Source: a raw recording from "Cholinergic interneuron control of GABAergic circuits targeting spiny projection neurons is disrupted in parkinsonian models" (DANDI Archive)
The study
The authors ask how striatal cholinergic interneurons, which release acetylcholine, act on GABAergic interneurons that regulate spiny projection neurons, comparing healthy mice with Parkinson's disease model mice.

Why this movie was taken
It is one of many repeated trials made to compare electrically evoked acetylcholine release between groups. This is a control mouse (male, C57BL/6; mouse 2, slice 1, field 3, trial 3). A live 280 µm sagittal slice of striatum is imaged by two-photon microscopy (920 nm). GRAB-ACh3.0 is a membrane sensor that brightens when it binds extracellular acetylcholine. Left: fluorescence, fixed contrast. Right: dF/F against the 3 s before the pulse, from -20% (black) to +150% (white). The field is a disc 50 µm across, 0.13 µm per displayed pixel; the black corners and central dot are unscanned. The clip has 173 frames, about 51 ms apart, from 0 to 8.836 s. A single electrical pulse is logged at 4.95 s (around frame 97), from a bipolar electrode outside the field. Three-frame smoothing blurs timing by about a frame each way; spatial smoothing, stronger on the right, hides fine detail. Fine flicker is photon noise. Motion and bleaching are uncorrected. No structures are labelled, and the recording was not chosen for what it shows.

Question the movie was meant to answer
Does the sensor signal change around a single electrical pulse and, if so, when, where, how much and for how long?

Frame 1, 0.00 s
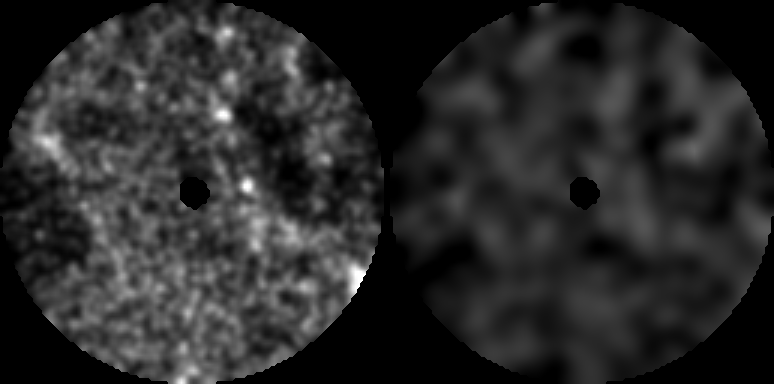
Striatal neuropil is resting here before any stimulus, with its acetylcholine sensor near baseline. Cholinergic interneurons are only about 1% of striatal neurons, but their axons branch densely, with a release site every few micrometres [PMC9142149], so release sites are probably scattered through this 50 µm disc. Other work shows that these cells fire on their own in slices, at about 3–10 Hz [PMC8878708], while acetylcholinesterase clears transmitter quickly and muscarinic autoreceptors restrain release. Released acetylcholine acts through nicotinic receptors on some GABAergic interneurons and dopamine axons, and through muscarinic receptors on spiny projection neurons and other cells.

GRAB-ACh3.0, built on a muscarinic receptor, sits in cell membranes, so the fine mesh of signal is probably packed dendrites, axons and other thin processes. The sensor-poor areas beside it, roughly 10–15 µm across, may be cell bodies whose interiors lack membrane sensor, or axon bundles. The few intense spots could be sensor-rich membrane or autofluorescence; brightness alone does not mark release.

The dF/F averages about 5% above the later reference level, with weak patches that one frame cannot separate from photon noise. Any tonic acetylcholine is already included in that baseline. The pulse at 4.95 s will test how much acetylcholine these axons release together, and how long the sensor reports it.

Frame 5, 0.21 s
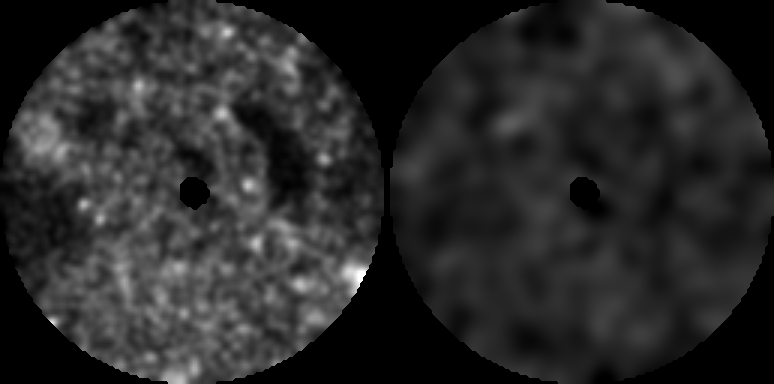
The striatal neuropil stays at rest, with no coordinated acetylcholine release visible over these 0.2 s. The weak dF/F patches of the first frame fade or rearrange within 50–100 ms, and the new ones are no stronger. That is how photon noise behaves here, because three-frame smoothing spreads each chance fluctuation over about 0.1 s. A small local release as weak as these patches could still hide among them.

The sensor-poor region now looks like a curved band, roughly 15 µm long and 5 µm wide, lined by sensor-bearing neuropil. It could be a capillary or an obliquely cut cell body or process. Its sharper outline probably reflects the smoother image, since the first frame had no earlier frame to be averaged with.

Cholinergic interneurons may still be firing spontaneously: single-site release could be too small or too local to detect here, and steady tonic acetylcholine would be hidden in the baseline.

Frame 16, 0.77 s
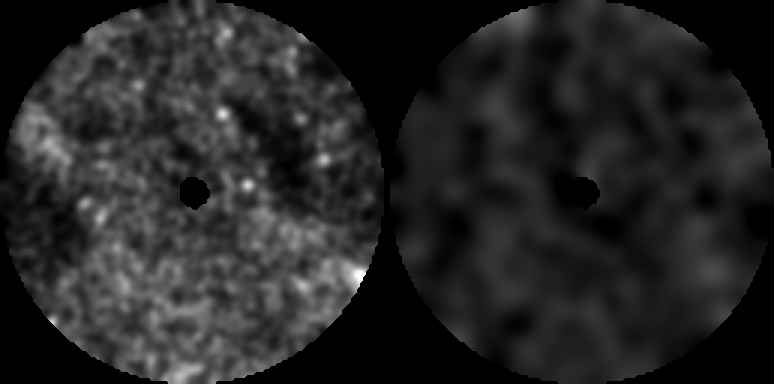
The striatal neuropil stays at rest, with no coordinated acetylcholine release detectable over this half second. A weak dF/F patch beside the central dot at 0.41 s and a streak along the sensor-poor band at 0.51–0.57 s both fade within about 0.1–0.2 s, and neither spreads. Photon noise explains them better than release, although a very small local event cannot be excluded.

The band and several intense spots near it keep their positions, so the tissue is not drifting sideways. Because those spots persist without a sustained dF/F rise, they are probably fixed structures, either sensor-rich membrane or autofluorescent material, and not sites caught releasing transmitter.

The field as a whole settles slightly, by a point or two of dF/F, which probably reflects early sensor bleaching, although a small fall in tonic acetylcholine would look the same. Spontaneous cholinergic firing, balanced by acetylcholinesterase, could maintain a tonic level beneath it.

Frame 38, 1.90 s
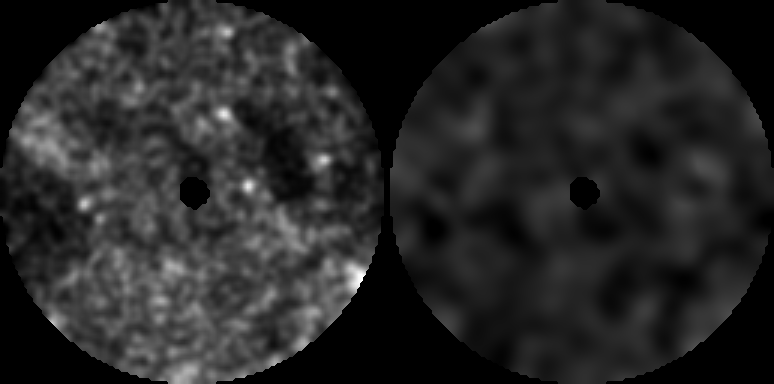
The striatal neuropil remains at rest through this further 1.1 s, with no sustained or spreading acetylcholine rise. All of these frames precede the 3 s reference window. Field-average dF/F slides gently from about 3–4% to near zero by 1.5–2 s, without any step. Early sensor bleaching probably explains this slow settling, but a small decline in tonic acetylcholine cannot be ruled out.

One weak patch deserves caution: it appears near an intense spot beside the sensor-poor band at 0.98, 1.34 and 1.90 s, but is missing or much weaker between those times. Repeated spontaneous release from a nearby cholinergic varicosity could recur in one place. However, the patch is no stronger than flicker elsewhere and lasts only about as long as smoothed photon noise, so noise where the baseline is dim is more likely; the band's outline also varies while its position holds.

Any spontaneous cholinergic firing is therefore not producing a detectable field-wide acetylcholine transient.

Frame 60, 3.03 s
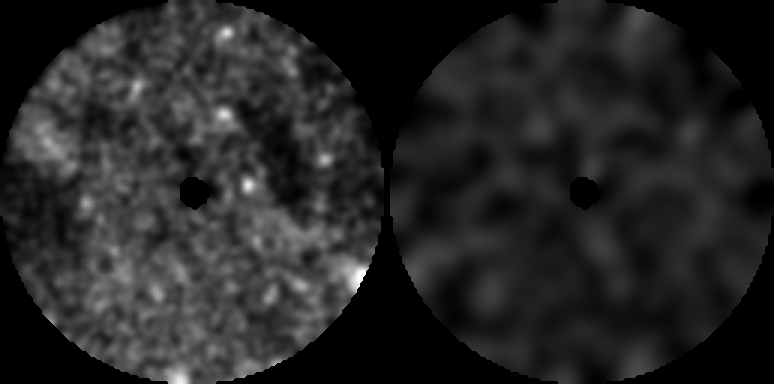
The striatal neuropil stays at rest, and its cholinergic axons produce no detectable field-wide acetylcholine rise over these 1.1 s. The patch beside the sensor-poor band at 1.90 s does not return at the same site. Later weak patches appear at different places around the band and are gone or changed about 0.2 s later, which further weakens the idea of one varicosity releasing repeatedly. Positive and negative flicker are both prominent here, as expected where few sensor molecules make the baseline dim, although slight focal movement could add to it.

From about 1.95 s these frames belong to the reference window, so a dF/F averaging near zero is partly built in. The stronger evidence for rest is that the neuropil's own fluorescence holds steady with no visible trend, and the band and bright spots keep their places. Balanced tonic release and clearance would remain invisible, so this stability does not show that the cholinergic interneurons are silent.

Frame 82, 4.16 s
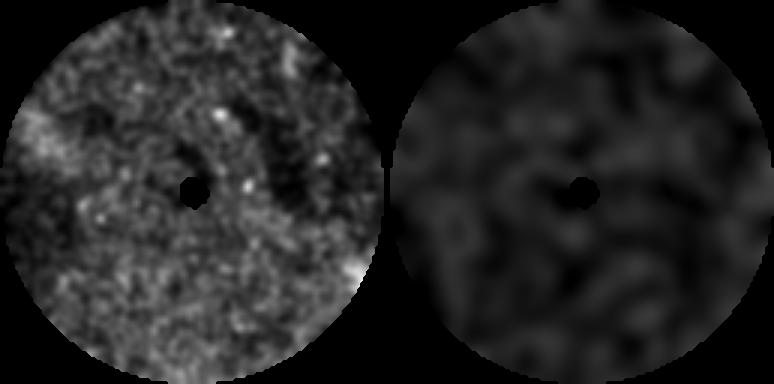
The striatal neuropil is still at rest 0.8 s before the pulse, and its cholinergic axons give no sustained or spreading acetylcholine rise. The strongest local candidate is an elongated dF/F patch at 3.96 s, on the outer side of the sensor-poor band, where the fixed spot also looks brighter and longer in the fluorescence. It reaches about 30% and is gone within 0.1 s. A small spontaneous release from a nearby varicosity could look like this. However, the patch lies where the baseline is dim and lasts only as long as three-frame smoothing stretches a single noisy frame, so photon noise is more likely.

The sensor-poor band, the bright spots and the larger dim area on the opposite side of the field keep their places, so the same tissue will be sampled when the pulse arrives. An evoked response would need to exceed this patchy flicker, or to rise across the neuropil together and outlast it.

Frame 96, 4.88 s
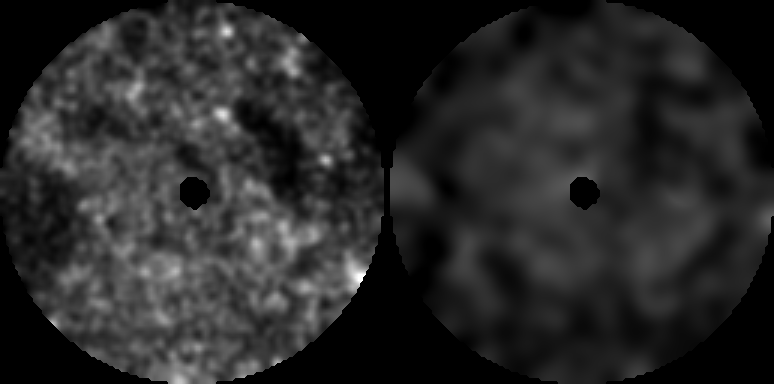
The striatal neuropil stays at rest until about 4.83 s, then shows its first broad sensor rise at 4.88 s. GRAB-ACh3.0 brightens modestly, perhaps 10–20% dF/F, over the central neuropil and the tissue on the near side of the sensor-poor band. The band itself stays dark, and the rim has not yet changed. Earlier patches were small and isolated, so this wider rise looks more like many cholinergic varicosities releasing together than like one site.

The pulse is logged at 4.95 s, so the rise seems to come slightly early. Three-frame smoothing gives each frame a quarter of the next one, making this probably the leading edge of evoked release pulled forward. Spontaneous synchronous release is possible but less likely.

An intense spot beside the band, clear at 4.78 s, has faded into the mesh, but the other bright spots have not faded with it. That fits photon noise better than a shift in focus. If acetylcholine is responsible, the rise should strengthen and outlast this frame.

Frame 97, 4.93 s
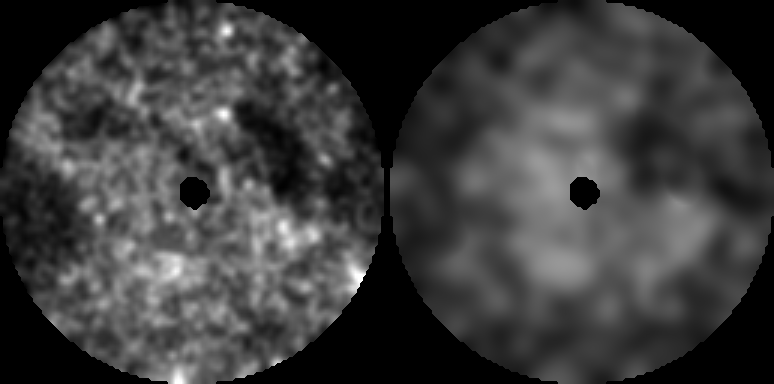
Cholinergic axons now appear to be releasing acetylcholine together: within one frame, GRAB-ACh3.0 across the central neuropil climbs from roughly 5–25% to about 40–75% dF/F. The near side of the sensor-poor band and the tissue past its end rise too, while the band responds least strongly nearby. The raw fluorescence also brightens in the neuropil, and the band and main dim areas hold their positions, so this is a change in sensor signal and not movement.

The pulse probably triggers action potentials directly in many cholinergic axons, and calcium entry then releases vesicles at scattered varicosities almost at once. Diffusion between them would help explain a broad, uneven rise without a single source.

The rim lags at roughly 5–35%. The same centre-first onset appears in other fields imaged the same way, from other animals, so it most likely comes from the scan reaching the rim before the pulse and the centre after it, not from acetylcholine spreading outward. Smoothing still explains the slight lead over the logged pulse.

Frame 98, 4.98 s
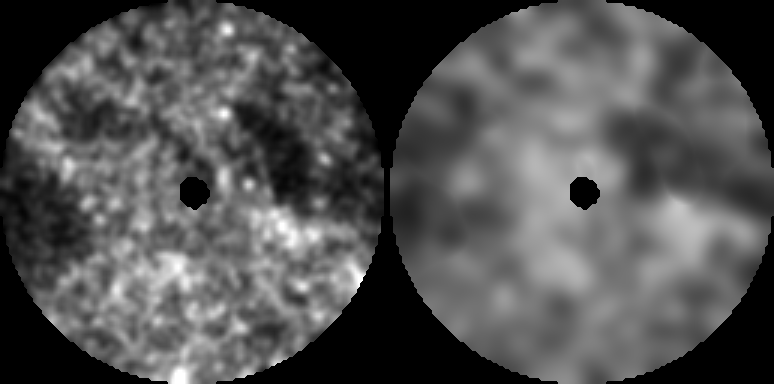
Acetylcholine release has now reached nearly all the sensor-bearing neuropil. The rim catches up, climbing from about 20% to about 50% dF/F on average, while the centre gains less and averages about 75%. The neuropil past the end of the sensor-poor band is strongest, at roughly 100–110%, and its own fluorescence brightens more than anywhere else.

The rim's catch-up within one frame favours near-simultaneous release from many varicosities, with scan order and smoothing producing most of its lag. Diffusion probably blends neighbouring sites, but acetylcholinesterase should limit its reach, so a wave from the centre is unlikely. Smoothing also spreads a sudden onset over about three frames, so the true rise may be faster than it looks.

The band and the larger dim area rise far less, to roughly 25–40%, with a steep edge beside the strongest patch. Their residual light is probably mostly background rather than sensor, so weak dF/F there does not show that acetylcholine is absent. The strongest patch may have denser or more active release sites, or sensor that responds more strongly; lower background alone is unlikely, because its absolute brightening is also the largest.

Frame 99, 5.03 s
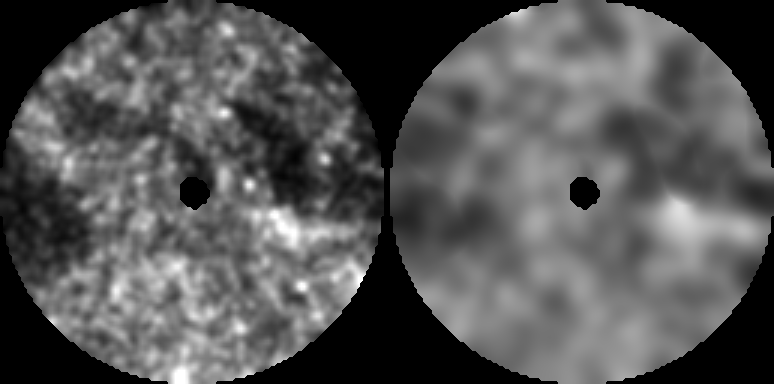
The evoked acetylcholine transient peaks here, about 0.1 s after the pulse, and the neuropil is changing from a rapid collective rise to a balance between clearance and sensor unbinding. GRAB-ACh3.0 averages about 57% dF/F over the field. The centre slips from about 75% to about 60%, while the outer neuropil edges up from about 50% to about 55–60%, so the response is more even.

The axons probably fired once and finished most of their release within milliseconds. Acetylcholinesterase may already be removing transmitter, with the sensor's own unbinding delaying the visible fall. The centre appears to turn first, but it also appeared to rise first, so the order of scanning is a better explanation than earlier clearance there.

The neuropil past the band's end still climbs, to roughly 110–130%, and its own fluorescence stays bright. Being strongest there in consecutive frames favours a real local difference in release or sensor responsiveness over momentary noise.

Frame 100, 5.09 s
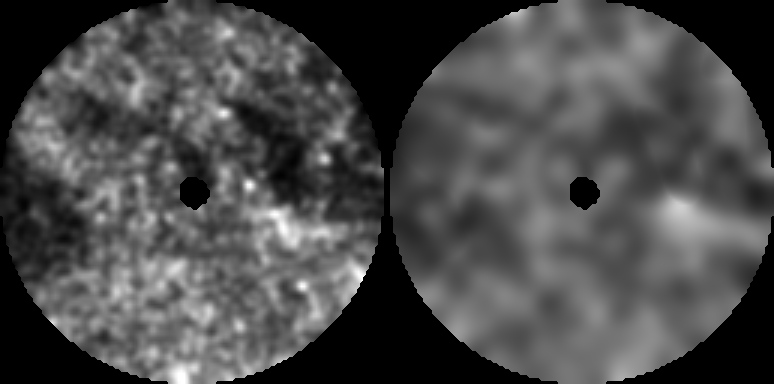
Evoked acetylcholine release now appears to be losing to clearance: the neuropil has passed its peak about 0.14 s after the pulse. GRAB-ACh3.0 falls by about a fifth in one frame, from about 57% to about 44% dF/F on average, and centre and rim now sit at the same level. The neuropil's own fluorescence dims slightly too. The centre's earlier dip therefore looks more like the start of this decay than flicker.

With no further pulse, acetylcholinesterase and dilution probably lower free transmitter, and sensor molecules unbind without being rebound. Autoreceptors could restrain later release, but nothing here isolates their effect.

The neuropil past the sensor-poor band's end stays brightest, at roughly 100–110%, and has faded little. Larger local release or slower clearance could explain this, as could more responsive sensor.

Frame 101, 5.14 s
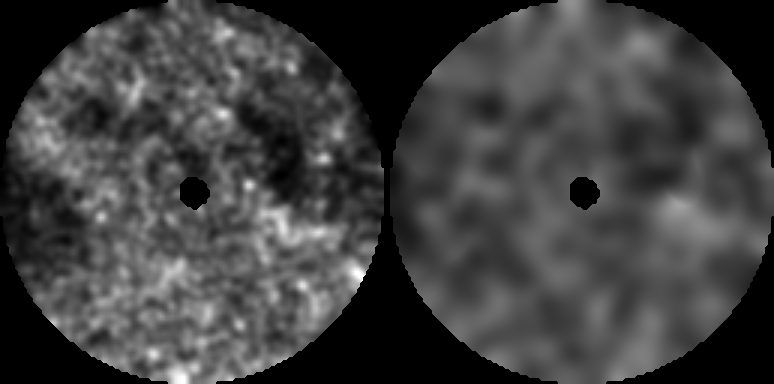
Acetylcholine clearance now dominates throughout the neuropil, about 0.2 s after the pulse. GRAB-ACh3.0 falls again, from about 44% to about 32% dF/F on average, and its own fluorescence dims slightly. A second consecutive, field-wide drop makes this decay rather than flicker. The fine mesh and bright spots are still in place, so the tissue has not moved.

The neuropil past the sensor-poor band's end now declines too, from roughly 100–110% to about 80–90%, but remains strongest. It fades where it stands, with no sign of spreading, which fits acetylcholinesterase removing transmitter locally better than acetylcholine diffusing outward from one source. Its starting level was higher, so a later fall need not mean slower clearance.

The signal loses about a quarter of its height in one frame, so sensor unbinding must be at least that fast here. In other striatal slices, blocking acetylcholinesterase greatly prolongs single-pulse GRAB-ACh3.0 signals [PMC13449880], so enzyme activity probably helps set this pace. The remaining signal probably combines leftover acetylcholine with sensor still unbinding, which cannot be separated here.

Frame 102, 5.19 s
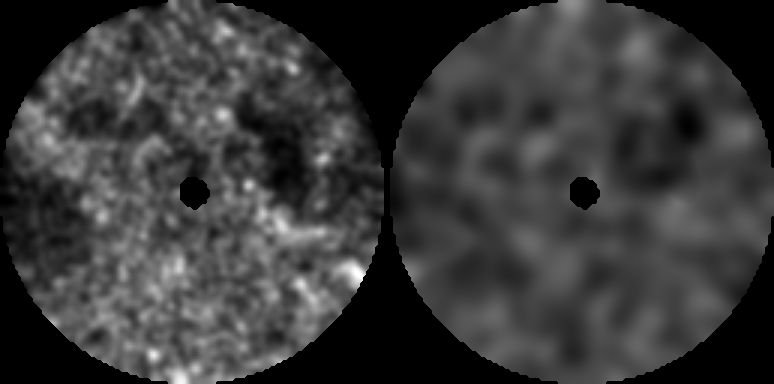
Acetylcholine clearance continues through the neuropil about 0.24 s after the pulse, with no sign of renewed release. GRAB-ACh3.0 slips from roughly 25–50% to about 15–35% dF/F over most of the tissue, and its own fluorescence dims a little as darker gaps re-emerge in the mesh. The signal is still above rest, so some acetylcholine, sensor that has not yet unbound, or both remain.

The neuropil past the sensor-poor band's end falls hardest, from about 80–90% to 50–55%, and now barely stands out from its surroundings. That weakens the idea of slower clearance there; a larger initial response, or more sensor relative to background, fits better.

A spot at the band's outer edge drops to about -20%, below baseline. A pause in cholinergic firing could lower tonic acetylcholine, but it should affect the neuropil broadly, so noise over a dim baseline is more likely.

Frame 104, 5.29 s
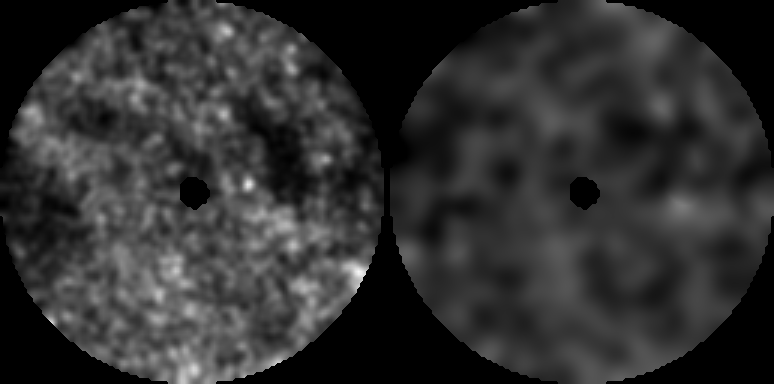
Acetylcholine clearance continues about 0.34 s after the pulse. GRAB-ACh3.0 slips to about 13% dF/F on average, mostly 0–25%. Each frame still loses about a quarter of what remains, as it has since just after the peak, so the shrinking steps come from one exponential decay and not a separate slow phase. That fits acetylcholinesterase removing what transmitter remains while sensor molecules unbind. No second rise appears, so there is no sign here of the cholinergic interneurons firing together again.

A small focus past the sensor-poor band's end remains near 45–55% while its surroundings fade, about two-fifths of its own peak when most neuropil is down to a quarter. Lingering acetylcholine could explain it, but so could noise on its larger initial response. The other local differences, including near-baseline patches around the larger dim area, are no bigger than flicker, so the field-wide decline is the reliable reading.

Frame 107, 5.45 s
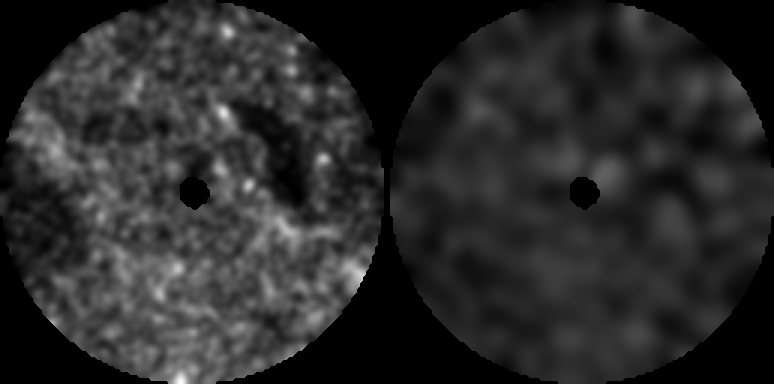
Acetylcholine clearance is nearly complete about 0.5 s after the pulse. GRAB-ACh3.0 eases to about 6% dF/F on average, roughly a tenth of its peak and close to its pre-pulse level. With no field-wide second rise, the response looks like one brief release that acetylcholinesterase has largely cleared. The small remainder could be leftover acetylcholine, sensor still unbinding, or a slight baseline offset.

The focus past the sensor-poor band's end drops from about 45–55% to 10–25%, so it did not mark a lasting pool of transmitter. From 5.39 s a patch beside the central dot reaches roughly 35–45%. Spontaneous release from a varicosity is possible, but equally strong patches appeared beside this dot at rest, where a dark gap in the mesh supplies few photons, so noise is the better explanation. The band and bright spots hold their positions.

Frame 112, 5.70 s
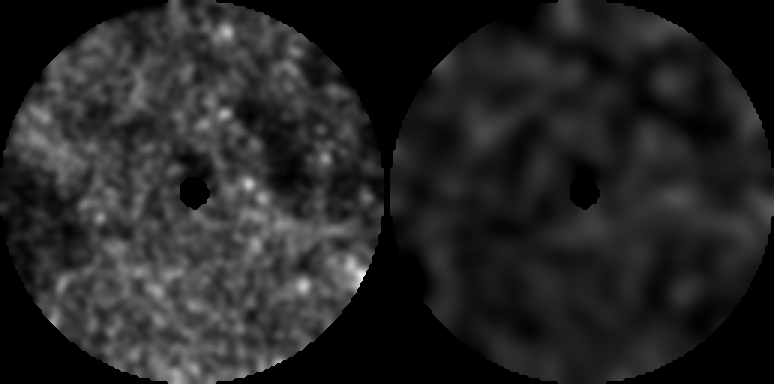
Acetylcholine clearance now looks essentially complete: the neuropil returns to its resting sensor level by about 0.65–0.75 s after the pulse. GRAB-ACh3.0 falls from about 6% to within 1% of baseline on average, and patches merely rearrange from frame to frame as they did at rest. Acetylcholinesterase has probably removed the evoked transmitter and most sensor has unbound. Any residue spread across the whole field is at most about 2%, though a weak local one could be hidden. The site past the sensor-poor band's end still averages about 15–20%, which may be slower local recovery but is within reach of the flicker there.

The patch beside the central dot fades within about 0.1–0.2 s, and tissue next to it falls near -20% by 5.65–5.70 s. Swings both ways at one dim site further weaken spontaneous release as the patch's cause.

Cholinergic interneurons often pause after synchronous activation in other work, but no broad dip below baseline appears here. If tonic acetylcholine is low, this sensor could miss such a pause.

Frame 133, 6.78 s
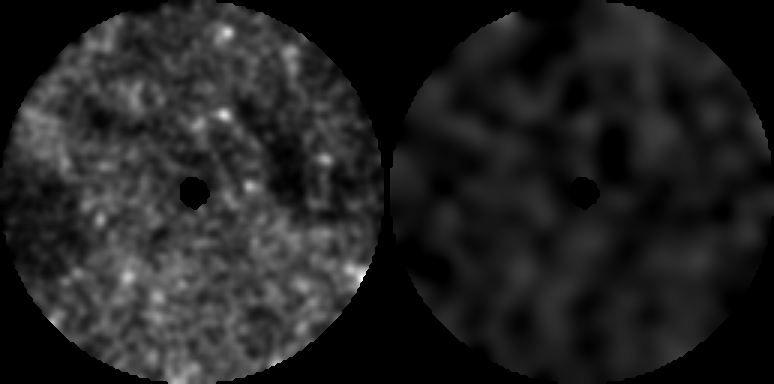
The striatal neuropil stays at rest from about 0.75 to 1.8 s after the pulse, with no second acetylcholine release and no broad undershoot. GRAB-ACh3.0 averages 1–2% below the reference, the continuation of a slow drift rather than a dip that follows the response. A single pulse therefore seems to have caused one brief release, without detectable rebound firing of the cholinergic axons together. Small local releases, or a pause in firing from a low tonic level, could still go unseen.

Weak patches beyond the sensor-poor band at 5.86 s and near the larger dim area at 6.42 s do not persist. At 6.78 s a small area between the central dot and the band falls to about -20%, just where a dark gap opens between thin processes. It fell almost as low at 5.96 s, and before the pulse, so photon noise over a dim baseline explains it better than reduced acetylcholine. The neuropil's own fluorescence is fading very slowly, probably by bleaching, and its landmarks hold position.

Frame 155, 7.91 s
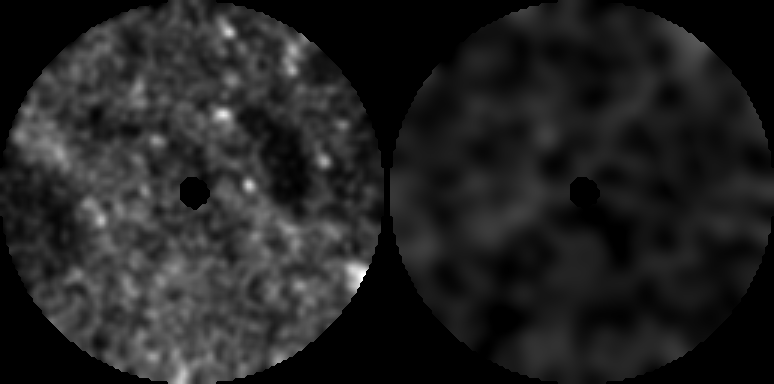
The striatal neuropil stays at rest from about 1.8 to 3.0 s after the pulse, with no renewed acetylcholine release by its cholinergic axons. GRAB-ACh3.0 averages about 2–3% below the reference level, the same gentle downward drift that ran through the rest of the record, so slow bleaching is its likely cause. The sensor shows no lasting after-effect beyond that. The evoked rise was therefore confined to roughly the first 0.7 s, with most of its decay in the first 0.3 s.

The local dip between the central dot and the sensor-poor band is gone by 6.99 s, supporting noise over reduced acetylcholine. Weak patches beyond the band at 7.35 s and at the nearby rim at 7.91 s resemble the resting flicker and do not establish spontaneous release.

A return to baseline shows that clearance has caught up, but not that the release machinery has recovered: autoreceptor inhibition or vesicle depletion could persist unseen, and only a second pulse would reveal it.

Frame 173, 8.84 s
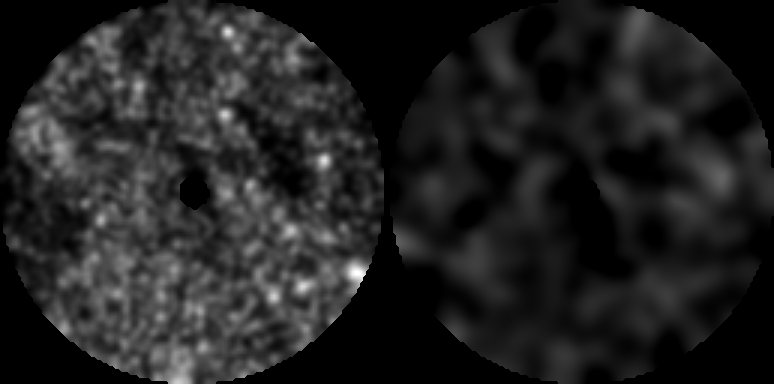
The striatal neuropil stays at rest to the end of the recording, 3.9 s after the pulse, with no second acetylcholine release. GRAB-ACh3.0 averages 2–3% below the reference until 8.68 s, in line with slow bleaching. At 8.84 s patches of roughly 30–45% appear beside dips to about -20%, but highs and lows are mixed and the neuropil's own fluorescence turns grainier without brightening overall. The last frame has no later frame to be smoothed with, so greater noise explains this better than scattered release. Small dips beside the central dot recur at 7.91 and 8.84 s, but they are too local to show a pause in cholinergic firing.

This pulse therefore evoked one field-wide transient: a rise within about 0.1 s to about 57% dF/F on average, with most places between 30% and 80%, then an exponential decay with a time constant near 0.18 s, reaching baseline by about 0.7 s. Synchronous release from many cholinergic axons, cleared by acetylcholinesterase, is the likeliest cause, though this trial tests neither with drugs.

